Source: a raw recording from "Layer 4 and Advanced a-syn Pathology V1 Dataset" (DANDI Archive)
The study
The authors inject alpha-synuclein preformed fibrils, which seed Lewy-like aggregates, into mouse primary visual cortex (V1) and image neuronal calcium there in vivo, in layer 4 (3-6 months after injection) and at an advanced stage of pathology (11-13 months, another mouse line).

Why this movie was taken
It is one of many recordings made to follow V1 activity, here a spontaneous run 6 months after injection in a live Scnn1a-Cre:GCaMP8s mouse. The file does not say whether this mouse got fibrils or was a control. Two-photon imaging of GCaMP8s, mainly in layer 4 excitatory neurons; it brightens when they fire and does not label aggregates. Left: fluorescence, fixed contrast. Right: same field, dF/F against each pixel's 30th percentile in this clip, 0% (black) to +67% (white); fine speckle is noise, embossed edges are tissue motion. Raw rate 10 Hz, 4 frames averaged, so 0.4 s per frame; 150 frames, 0 to 59.6 s of clip time, an excerpt (raw frames 2349-2948 of 3000). Frames rigidly aligned, smoothed and downsized; bleaching not corrected. Spatial scale not recorded; the picture may be rotated or mirrored. Not chosen for its content; it may be uneventful.

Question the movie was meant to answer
Which cells, if any, change in brightness during the spontaneous run, when, and are changes isolated or shared across the field?

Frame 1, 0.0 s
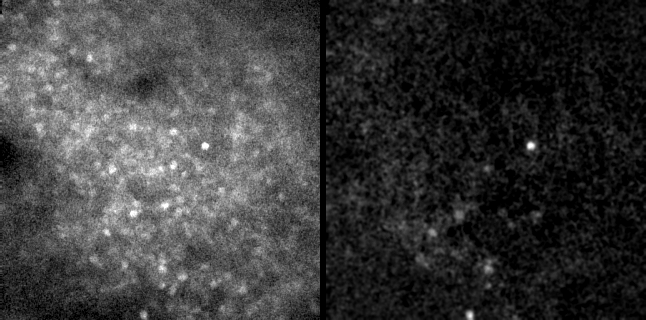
The tissue is primary visual cortex of a living mouse, and the cells reporting are mainly layer 4 excitatory neurons. In V1 generally, these cells receive thalamic input and relay it within the local cortical circuit; without a stimulus they still fire, driven by ongoing thalamic and recurrent activity and by arousal. Each spike opens voltage-gated calcium channels, and calcium binding makes GCaMP8s brighten, then fade over several hundred milliseconds or more as calcium is cleared. Seeded alpha-synuclein could disturb synapses and excitability, but aggregates are unlabelled here and this animal's treatment is unknown, so the run can only show who fires, and whether together.

At this moment activity is sparse. Many somata sit in a diffuse glow, probably neuropil, and the dark gaps are probably blood vessels or their shadows. Most of these visible cells are near baseline, so their resting brightness reflects indicator level and resting calcium rather than firing now. One soma near the middle of the field stands far above its own baseline, as does another at the field's edge, and a loose group between them is weakly raised. The neuropil shows no strong field-wide rise, which argues against a shared population event. The clip starts mid-recording, so when these cells began firing is unknown.

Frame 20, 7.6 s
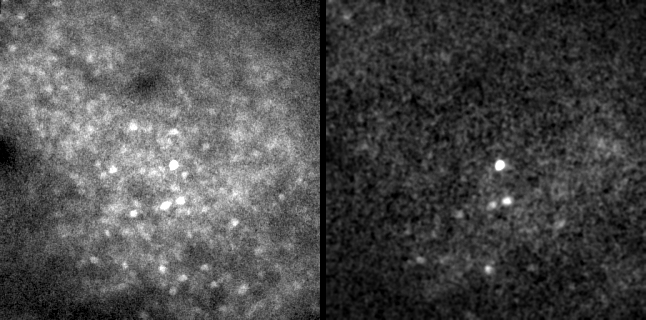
Activity passes from one small set of neurons to another while most of layer 4 stays near baseline. The soma that stood out at mid-field fades over about 2 s, and the one at the field's edge also falls back; firing probably stopped or tapered as calcium was pumped out. A neuron in the loose group peaks near 1.2 s and then declines, while another there stays raised throughout and is strongest near 4.4-5 s.

From about 3 s, two somata near the middle brighten. One jumps up within about 1.5 s and the other builds more gradually from 2 s; both reach the top of the display range by 4.8 s and stay high, apart from a brief dip near 5.6 s, with a weaker neighbour beside the second. Such long signals suggest repeated spiking, with calcium entering faster than it is cleared, rather than a single spike. Their overlap could reflect shared input, but one episode could be coincidence.

The background lifts by about 11% near 2 s, near 4 s and again now, having dropped between. The somata keep their pattern through these swings, so weak shared neuropil activity is likelier than a focus shift, though a uniform change in light cannot be excluded.

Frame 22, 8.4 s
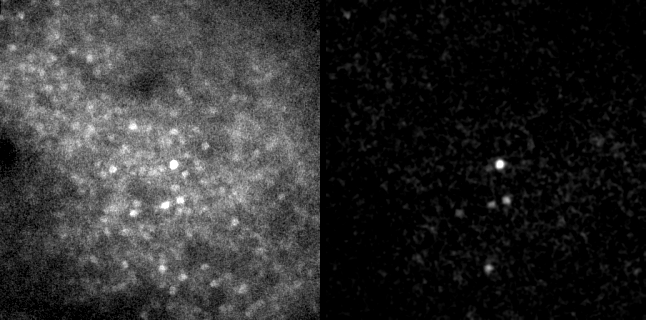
The weak field-wide lift ends within 0.8 s, while the few strongly active neurons stay above baseline. The diffuse glow between somata falls by about 14% of baseline across nearly the whole field. The somata keep their pattern and sharpness as it falls, so the tissue probably did not change depth; shared drive to the neuropil has more likely dropped and the indicator is releasing its calcium, a speed plausible for GCaMP8s. Other work reports strong neuropil signals with this indicator family (PMC10060165). A uniform change in light remains possible.

The strongest mid-field neuron remains at the display ceiling, so its calcium is still high, although its exact course is hidden. The brighter of the pair near it declines, its weaker neighbour less so, and the active soma farther from mid-field also dims. Because the background falls at the same time, some of this loss is probably surrounding signal rather than reduced firing. The persistence of these somata shows that their activity is not just a by-product of the shared lift.

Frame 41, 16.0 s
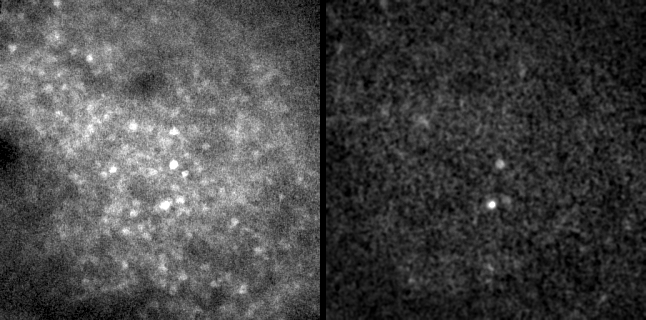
Activity moves between neighbouring neurons while a shared background signal rises and falls twice across layer 4. The strongest mid-field neuron fades in steps from about 9 s and is almost at baseline by 15.2 s, so its sustained firing has probably ended and calcium is being cleared. In the nearby pair, the formerly weaker neuron brightens three times, near 9.2, 12.8 and 15.6-16.0 s, which suggests repeated bursts. Its partner fades to baseline by 12 s and then shows only smaller lifts, so adjacent cells do not simply share one drive.

The diffuse glow is lowest near 12 and 14.4 s, and lifts at 12.4-12.8 s and again from 15.6 s. The bursting neuron's second and third peaks fall on these lifts but gain about twice as much as the glow, so its own calcium must also rise. The mid-field neuron recovers partly at the same times, perhaps through shared recurrent input or an arousal change. The field keeps its fine pattern through each swing, which favours neuropil calcium over a change of depth, without excluding a uniform change in light.

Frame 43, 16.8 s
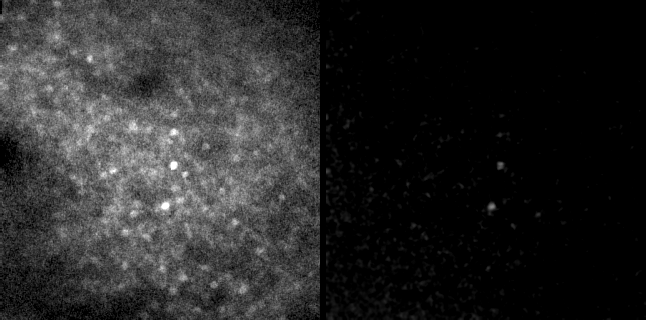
A shared lull probably settles over layer 4, and one bursting neuron loses calcium at the same time. The glow falls across the field in two steps, at 16.4 and 16.8 s, by about 18% of baseline in all, and most of layer 4 ends below its own baseline. That baseline is a low percentile of a signal that keeps fluctuating, so a dip below it is what a pause in neuropil activity would look like and needs no special cause. The image jumps sideways by a small fraction of a soma's width, so the tissue did move slightly, but the pattern of somata is preserved and no change of depth is evident. Less synaptic drive to the neuropil is therefore the likelier reading; a uniform change in light remains possible.

Two neurons remain above baseline: the repeatedly bursting one and the formerly strongest mid-field one. The burster drops about twice as far as the glow, so its own calcium is falling, probably after its latest burst. The mid-field neuron loses little more than its surroundings, so its calcium is probably still somewhat raised.

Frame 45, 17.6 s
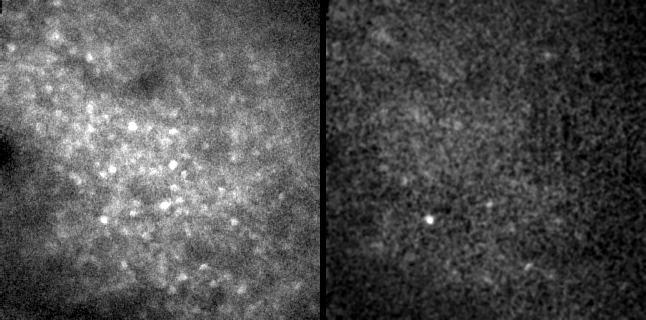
One layer 4 neuron fires a strong burst as the shared background signal rises sharply. Little changes until 17.2 s; then, within one 0.4 s frame, the glow rises by about 20% of baseline across nearly the whole field, the largest step so far. The somata keep their pattern through it, so a return from another depth is unlikely. A rise this fast suits synchronous activity in neuropil reported by GCaMP8s, which in other work responds within milliseconds (PMC10060165), although a sudden uniform change in light cannot be excluded.

Most somata rise only with their surroundings and show no burst of their own. One neuron, off to the side of the persistently active pair, instead goes from baseline to near the display ceiling, about 45% above what its surroundings explain. It has probably fired a burst, perhaps driven by the same input that lifted the neuropil, though one coincidence cannot show that.

The two neurons that had stood out barely change while the tissue around them brightens, so they lose most of their excess. Their calcium is probably still being cleared after their earlier firing.

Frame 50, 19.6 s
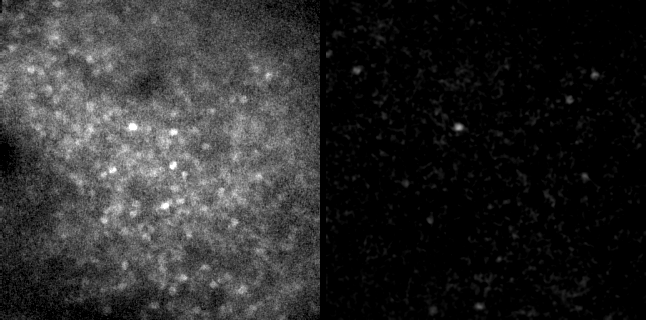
Firing passes from one layer 4 neuron to another, and several scattered cells join in on the crest of the shared lift. The neuron that burst at 17.6 s already weakens by 18.0 s and falls to within about 15% of its surroundings by 18.8 s. Its soma remains visible, so calcium clearance after a burst is likely. As it fades, a neuron closer to mid-field rises from 18.4 s and is strongly raised at 18.8 and 19.2 s, probably from a new burst. Sequence alone does not show that one drove the other.

At 18.4-18.8 s at least three other somata, on opposite sides of the field, rise together to more than 40% above baseline, and others follow less strongly. They stand out from the tissue around them and outlast the glow, so shared input to a scattered subset is a reasonable guess.

The glow holds high until 18.4 s, eases, then drops below baseline within the last 0.4 s. Somata keep their appearance, so reduced neuropil calcium is likelier than a depth shift, with a uniform light change still possible. The second neuron's final dimming is partly this shared loss.

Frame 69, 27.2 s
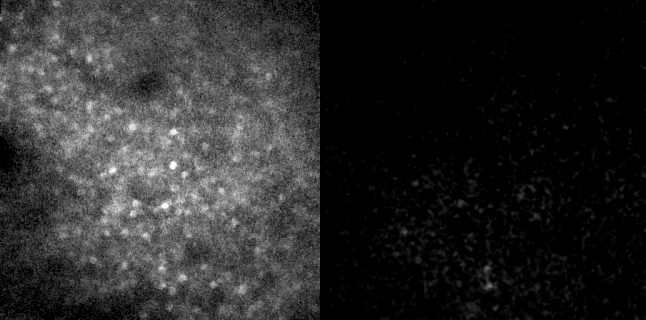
Layer 4 enters a quieter spell, with no neuron firing as strongly as those that peaked between 17.6 and 19.2 s. The neuron closer to mid-field loses most of its excess by 20.0 s, recovers partly at 21.2 s and fades by 23.2 s. At 21.2 s two other neurons rise with it to about 40-45% above baseline and stay raised for nearly 2 s, one of them returning briefly at 24.8 s. They have probably fired modest bursts. By 26.0 s almost none stand out.

The glow is low at 20.0-20.4 s, raised from 20.8 to 22.4 s, low again at 23.2 s, and lifts at 24.8 and 26.4 s with a trough at 25.2-26.0 s. The three neurons rise with the first lift. The fine pattern of somata is preserved across these swings, so pulses of shared neuropil activity are likelier than tissue moving in depth, though a uniform change in light could contribute.

By 27.2 s the lift of 26.4 s has drained from most of the field and lingers weakly on only one side. Such uneven decay suggests that parts of the neuropil differ in their drive, but the difference is small.

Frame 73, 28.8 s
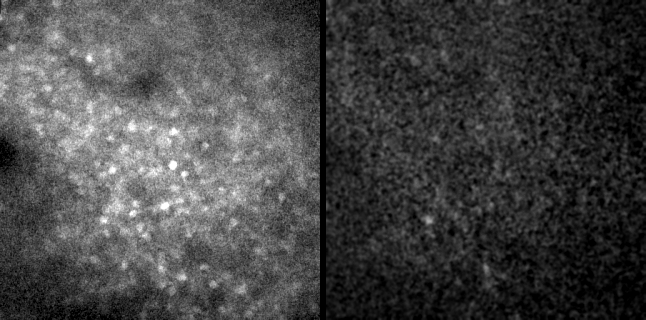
Layer 4 stays largely quiet, and the clearest activity comes from a neuron that has fired before. A soma to the side of mid-field, the same one that burst at 17.6 s, is faintly raised at 28.4 s and is the clearest one above baseline at 28.8 s, though well below its earlier peak. It outgrows the glow around it by about 30%, so it has probably fired again; a second burst within 12 s hints at a cell more excitable, or more often driven, than its neighbours. A close pair of somata near the field's edge is raised from 27.2 s, suggesting modest residual calcium or occasional spikes; by 28.8 s one has faded and the other persists weakly.

The glow rises patchily at 27.6 s, falls back at 28.0 s, then spreads across almost the whole field by 28.8 s. The pattern of somata is unchanged through this, so a weak shared rise in neuropil calcium is likelier than tissue shifting in depth, though a uniform change in light cannot be excluded.

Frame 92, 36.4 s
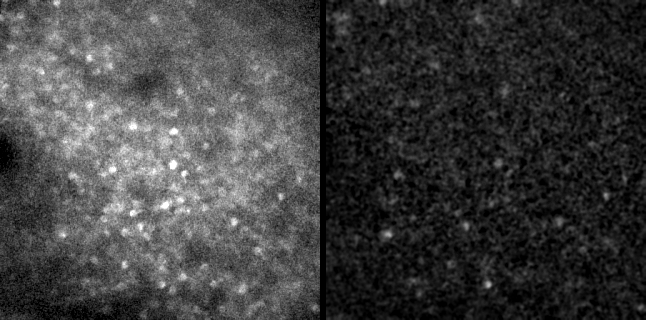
Layer 4 leaves its quiet spell as several neurons fire in staggered, partly overlapping episodes. By 30.0 s the soma singled out at 28.8 s is near baseline and another close to it has risen, peaking at 30.4 s. At 31.2 s a neuron toward the far side is clearest, and by 32.8 s a bright mid-field neuron and one nearer the margin stand out. The mid-field neuron has climbed in steps since 30.8 s and holds its signal through dips in the glow, so its calcium increase, probably from repeated spiking, is not just shared background.

A neuron to its side rises abruptly and peaks at 33.6 s; the mid-field neuron peaks one frame later, at 34.0 s, with a small cluster that includes the 28.8 s soma. Shared input could explain this overlap, which falls on one of the strongest field-wide lifts so far; the lift also inflates their signal. As the glow falls by 35.2 s, both strong neurons lose about half of their signal, and traces persist at 36.4 s.

Two other somata near the field's margins peak at 36.0-36.4 s, about 40% above their surroundings, so each has probably fired a burst of its own.

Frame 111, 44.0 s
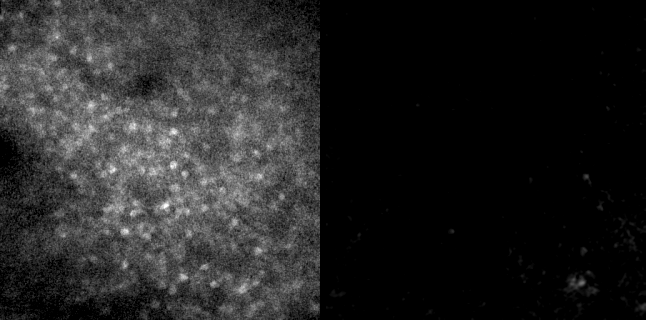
A brief cluster of firing is followed by one layer 4 neuron active for several seconds. At 36.8 s a soma at one corner brightens to about 60% above baseline for a single frame, and at 37.2 s several scattered neurons rise together just as briefly while the glow falls, perhaps through a common input. One of them, toward the far side, continues largely on its own: it dips to 38.0 s, is strongly raised from 38.8 to 40.0 s, then declines slowly and leaves only a trace by 44.0 s. Repeated spiking followed by calcium clearance fits this course; it stayed raised at 37.6-38.0 s, when the glow was well below baseline, which argues against shared background. A second neuron, across the field, peaks near 40.0 s and stays weakly raised to about 43 s.

The two marginal somata of 36.4 s are near baseline by 37.6 s. A small cluster near one corner builds to 42.8 s and outlasts the glow, probably through modest firing, and several other somata near the margins rise at 42.0-42.8 s.

By 44.0 s the glow is below baseline nearly everywhere except around that corner. The somata keep their pattern, so a lull in shared neuropil activity is likelier than a depth shift, though a uniform light change could also dim the field.

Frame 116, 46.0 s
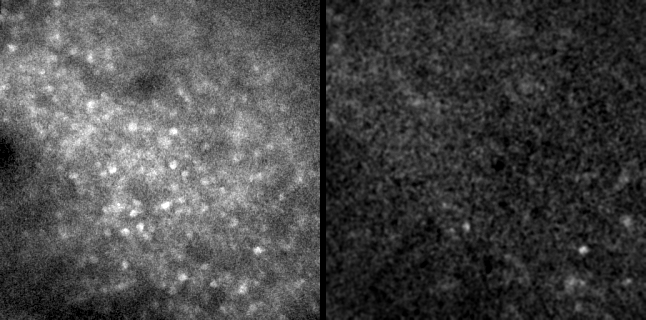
One layer 4 neuron beside the corner cluster goes into a burst of its own while the tissue around it recovers from the drop at 44.0 s. Its soma is only weakly raised from 44.8 to 45.2 s, then climbs at 45.6 s and stands out most at 46.0 s. Between those last two frames the glow barely changes, so calcium entry from repeated spiking fits better than shared background. A neuron nearer the margin peaks at 45.6 s and already dims as the first keeps rising, and a third, in the group below mid-field and already active near 30 s, stands out only at 46.0 s. The staggered timing argues against one synchronous drive.

The glow recovers by about 13% of baseline in one frame at 44.4 s, dips slightly, then lifts almost everywhere from 45.2 s. The pattern of somata does not change as it rises, so returning neuropil calcium is likelier than a depth shift, with a uniform light change still possible. The corner cluster stays weakly raised but stands out less, which suits modest, waning firing.

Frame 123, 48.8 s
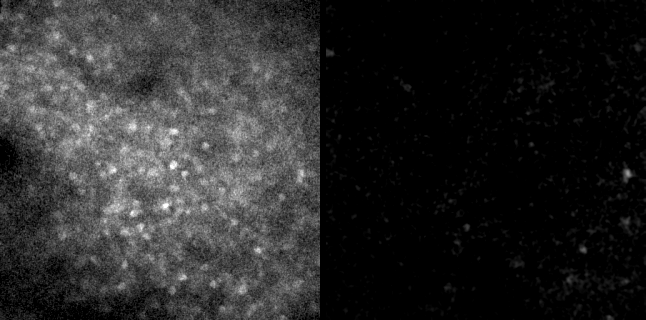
Several layer 4 neurons on one side of the field fire in overlapping but staggered episodes. The neuron beside the corner cluster stays strongly raised through 47.2 s, with a dip at 46.4 s that coincides with a fall in glow, then drops at 47.6 s as its burst probably ends and calcium is cleared. A soma at the nearby margin is faint at 46.4 s, strongly raised by 46.8 s, peaks at 47.6 s and is still the clearest at 48.8 s, so it has probably kept spiking. Three other marginal somata are raised around 46.8 s and fade sooner. In the group below mid-field, several neighbours lift together near 47.2 s. Shared local input is possible, since so many of these cells lie close together, but the different durations argue against one synchronous event.

From 48.4 to 48.8 s the glow drops by about 12% of baseline almost everywhere, while the pattern of somata stays the same. A fall in shared neuropil activity is likelier than a depth shift, and it accounts for part of the somata's final dimming. A faint streak beside a dark gap near 47.2 s is probably a weakly active soma with a process running from it, though it barely rises above the noise.

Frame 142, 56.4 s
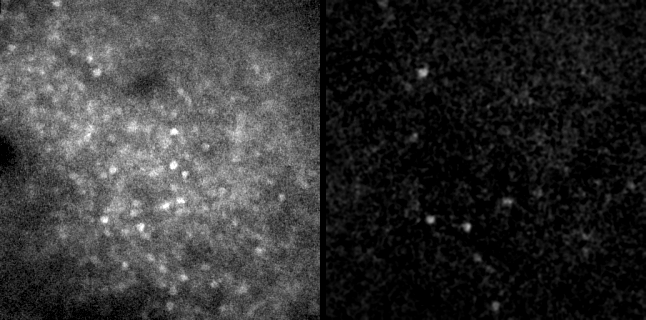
Layer 4 passes through another apparent lull, then neurons, several of them active before, fire one after another. The marginal soma that led at 48.8 s is weaker at 50.0 s and no longer stands out by 51.2 s. The glow is far below baseline at 49.2 s and again at 51.2-51.6 s, yet somata keep their pattern, so reduced shared neuropil activity is likelier than a depth shift; a uniform drop in light is also possible. Only at 52.8 s is the fine pattern briefly disturbed, so tissue movement may colour that moment.

As the glow returns, first on one side, a neuron in the group below mid-field, the one that stood out at 46.0 s, is raised at 52.4 and 54.0 s, peaks at 55.2 s and is lower but still raised at 56.4 s, which suggests repeated spiking. A few somata near the corner cluster are raised at 55.2 s and fade.

At 55.6 s the neuron that burst at 17.6 s, beside that group, fires again and then declines. By 56.0 s one near the large dark gap follows and stands out clearly at 56.4 s. The glow falls from 55.6 to 56.4 s, so shared background cannot explain them; each has probably fired a burst. Their overlap may reflect common input or coincidence.

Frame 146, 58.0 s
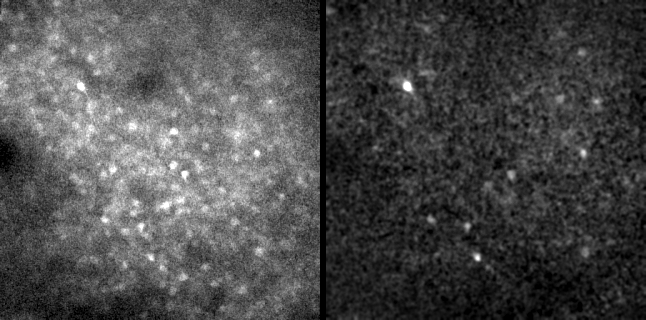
A new layer 4 neuron near the large dark gap fires strongly, beside the one that stood out at 56.4 s. Its soma is inconspicuous until 56.8 s, raised at 57.2 s and at the display ceiling by 57.6 and 58.0 s, well above the glow, so repeated spiking is likely. A short process leaving it brightens at 57.2 s too, is strongest at 57.6 s and slightly fainter by 58.0 s; it is probably a dendrite with calcium entry of its own. Its neighbour meanwhile fades, so the two cells do not follow one time course.

Across the field, another neuron peaks at 57.2 s and then declines, while one below mid-field builds to 58.0 s as the two in that group active earlier weaken.

The glow rises first on the far side at 56.8 s, then everywhere. Three or four somata on that side rise with it to about 40-45% at 57.2-57.6 s, well above their surroundings. Local neuropil and nearby cells rising together suggest shared local input, although the pattern of somata gives no sign of refocusing. About a sixth of the somata that are ever clearly active are raised together at 57.2 s, so firing is still sparse but more clustered than in most of the run.

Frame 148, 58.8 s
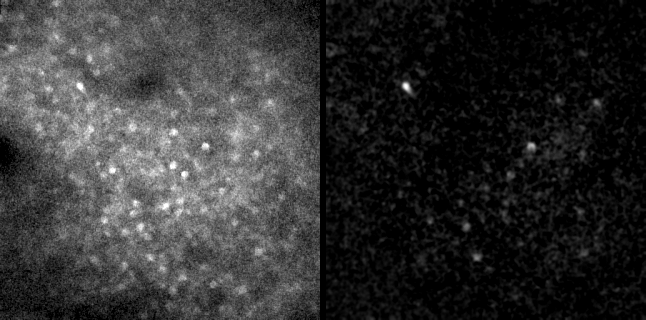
A mid-field layer 4 neuron begins to fire as several others taper off. Its soma is barely distinguishable at 58.0 s, emerges at 58.4 s and is clearly raised at 58.8 s. It rises while the glow falls, so calcium entry from spiking is likelier than shared background. It sits at the position of the neuron that led at 0.0 s, so the same cell has probably become active again.

The neuron near the large dark gap stays at the display ceiling at 58.4 s and remains the strongest at 58.8 s. By then it has lost at least 20% of baseline while the glow lost about 8%, so its calcium has begun to fall and its spiking has probably slowed; its process is still visible. The neuron that had been building below mid-field already weakens by 58.4 s, when the glow has dropped only a little, so its burst has probably ended. The one across the field that peaked at 57.2 s is nearly gone by 58.8 s.

The glow then falls within one frame, least around the new neuron. The somata keep their pattern, so declining shared neuropil activity is likelier than an uneven depth shift, and weak local activity may add to the remaining patch; a uniform light change is also possible.

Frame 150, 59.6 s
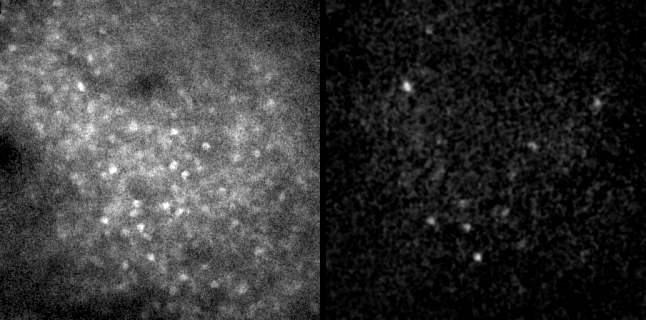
Layer 4 ends the clip as it has behaved throughout, with a few neurons active on overlapping but separate courses. The mid-field neuron that emerged at 58.4 s holds its signal above its surroundings at 59.2 s, while the glow drops below baseline, then loses much of it by 59.6 s as the glow recovers, so its burst has probably ended. A neuron in the group below mid-field does the reverse: it stays raised through the low glow and is clearly brighter at 59.6 s, probably from further spiking. A neighbour also stands out more, partly helped by the returning background.

The neuron near the large dark gap dips and recovers by more than the glow does, so its calcium remains high and it may have spiked again, but its process is faint, perhaps through local clearance.

The glow's fall and return leave the pattern of somata in place, so they are likelier to be shared neuropil activity than tissue movement, although a uniform light change cannot be excluded. Across the run, somatic activity was sparse and mostly staggered, with small clusters of co-active cells but no field-wide burst of somata; this alone says nothing about alpha-synuclein's effect.

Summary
In V1, layer 4 excitatory neurons receive thalamic and recurrent input. Their spikes admit calcium, which brightens GCaMP8s until the calcium is cleared. Here a few neurons at a time were active while most stayed near baseline. At 0.0 s a mid-field neuron and one at the field's edge led. From about 3 s a mid-field neuron and a nearby pair took over, one of the pair brightening repeatedly to 16.0 s. Two others peaked in turn at 17.6 and 18.8-19.2 s, with several scattered cells joining at 18.4 s, before a quieter spell to about 28.8 s. Staggered episodes followed: several neurons near 34.0 s, a brief cluster at 36.8-37.2 s, one largely alone at 38-41 s, and others near the field's margins at 45.6-48.8 s. From 52.4 s, activity moved through the group below mid-field, and a neuron near the large dark gap stayed high from 57.6 s. The glow rose and fell repeatedly, by up to 20% of baseline within 0.4 s. The pattern of somata did not change with it, so shared neuropil calcium is likelier than tissue moving in depth; a uniform change in light is not excluded.

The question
The movie answers this partly. Individual somata clearly brighten and fade on separate, sometimes overlapping courses. Isolated peaks are clear at 17.6 s and 38.8-40.0 s; 48.8 s shows one marginal neuron standing out against low background. Typically about 4 of some 70 somata that were ever clearly active were raised at once, with at most 11, at 57.2 s. This is somewhat more clustered in time than chance, but no field-wide burst of somata appears. The diffuse glow, by contrast, is shared by the whole field, as neuropil is in other V1 recordings, where it is far more coherent than cell firing (PMC5519560). Its cause is not proven here. Brief spikes and the start of the earliest episodes remain unresolved, and with treatment unknown, nothing can be attributed to alpha-synuclein.

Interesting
1. Some neurons stay raised for seconds, notably at 4-9 s and 57.6-59.6 s. This could mean repeated spiking or slow calcium clearance. I am fairly sure the signals are long, but unsure of the cause. Targeted patch recording during imaging would separate these, and fibril and control mice could then be compared.

2. Some neurons re-enter activity: the one that burst at 17.6 s, to the side of mid-field, is active again at 28.8, 34.0 and 55.6 s, and one in the group below mid-field at 30.4, 46-48 and 55.2 s. The mid-field position of 0.0 s is active again at 58.8 s. Certain neurons may be more excitable or share recurring input. I am fairly confident about the repeats, less about the reason. Tracking cells across the full recording, with a shuffle test, would check this.

3. The field-wide glow and the number of active somata tend to rise together. Shared input or arousal could drive both, but a uniform light change could also push somata over threshold, so confidence is moderate to low. A calcium-insensitive reference label, with pupil and running records, would test it.

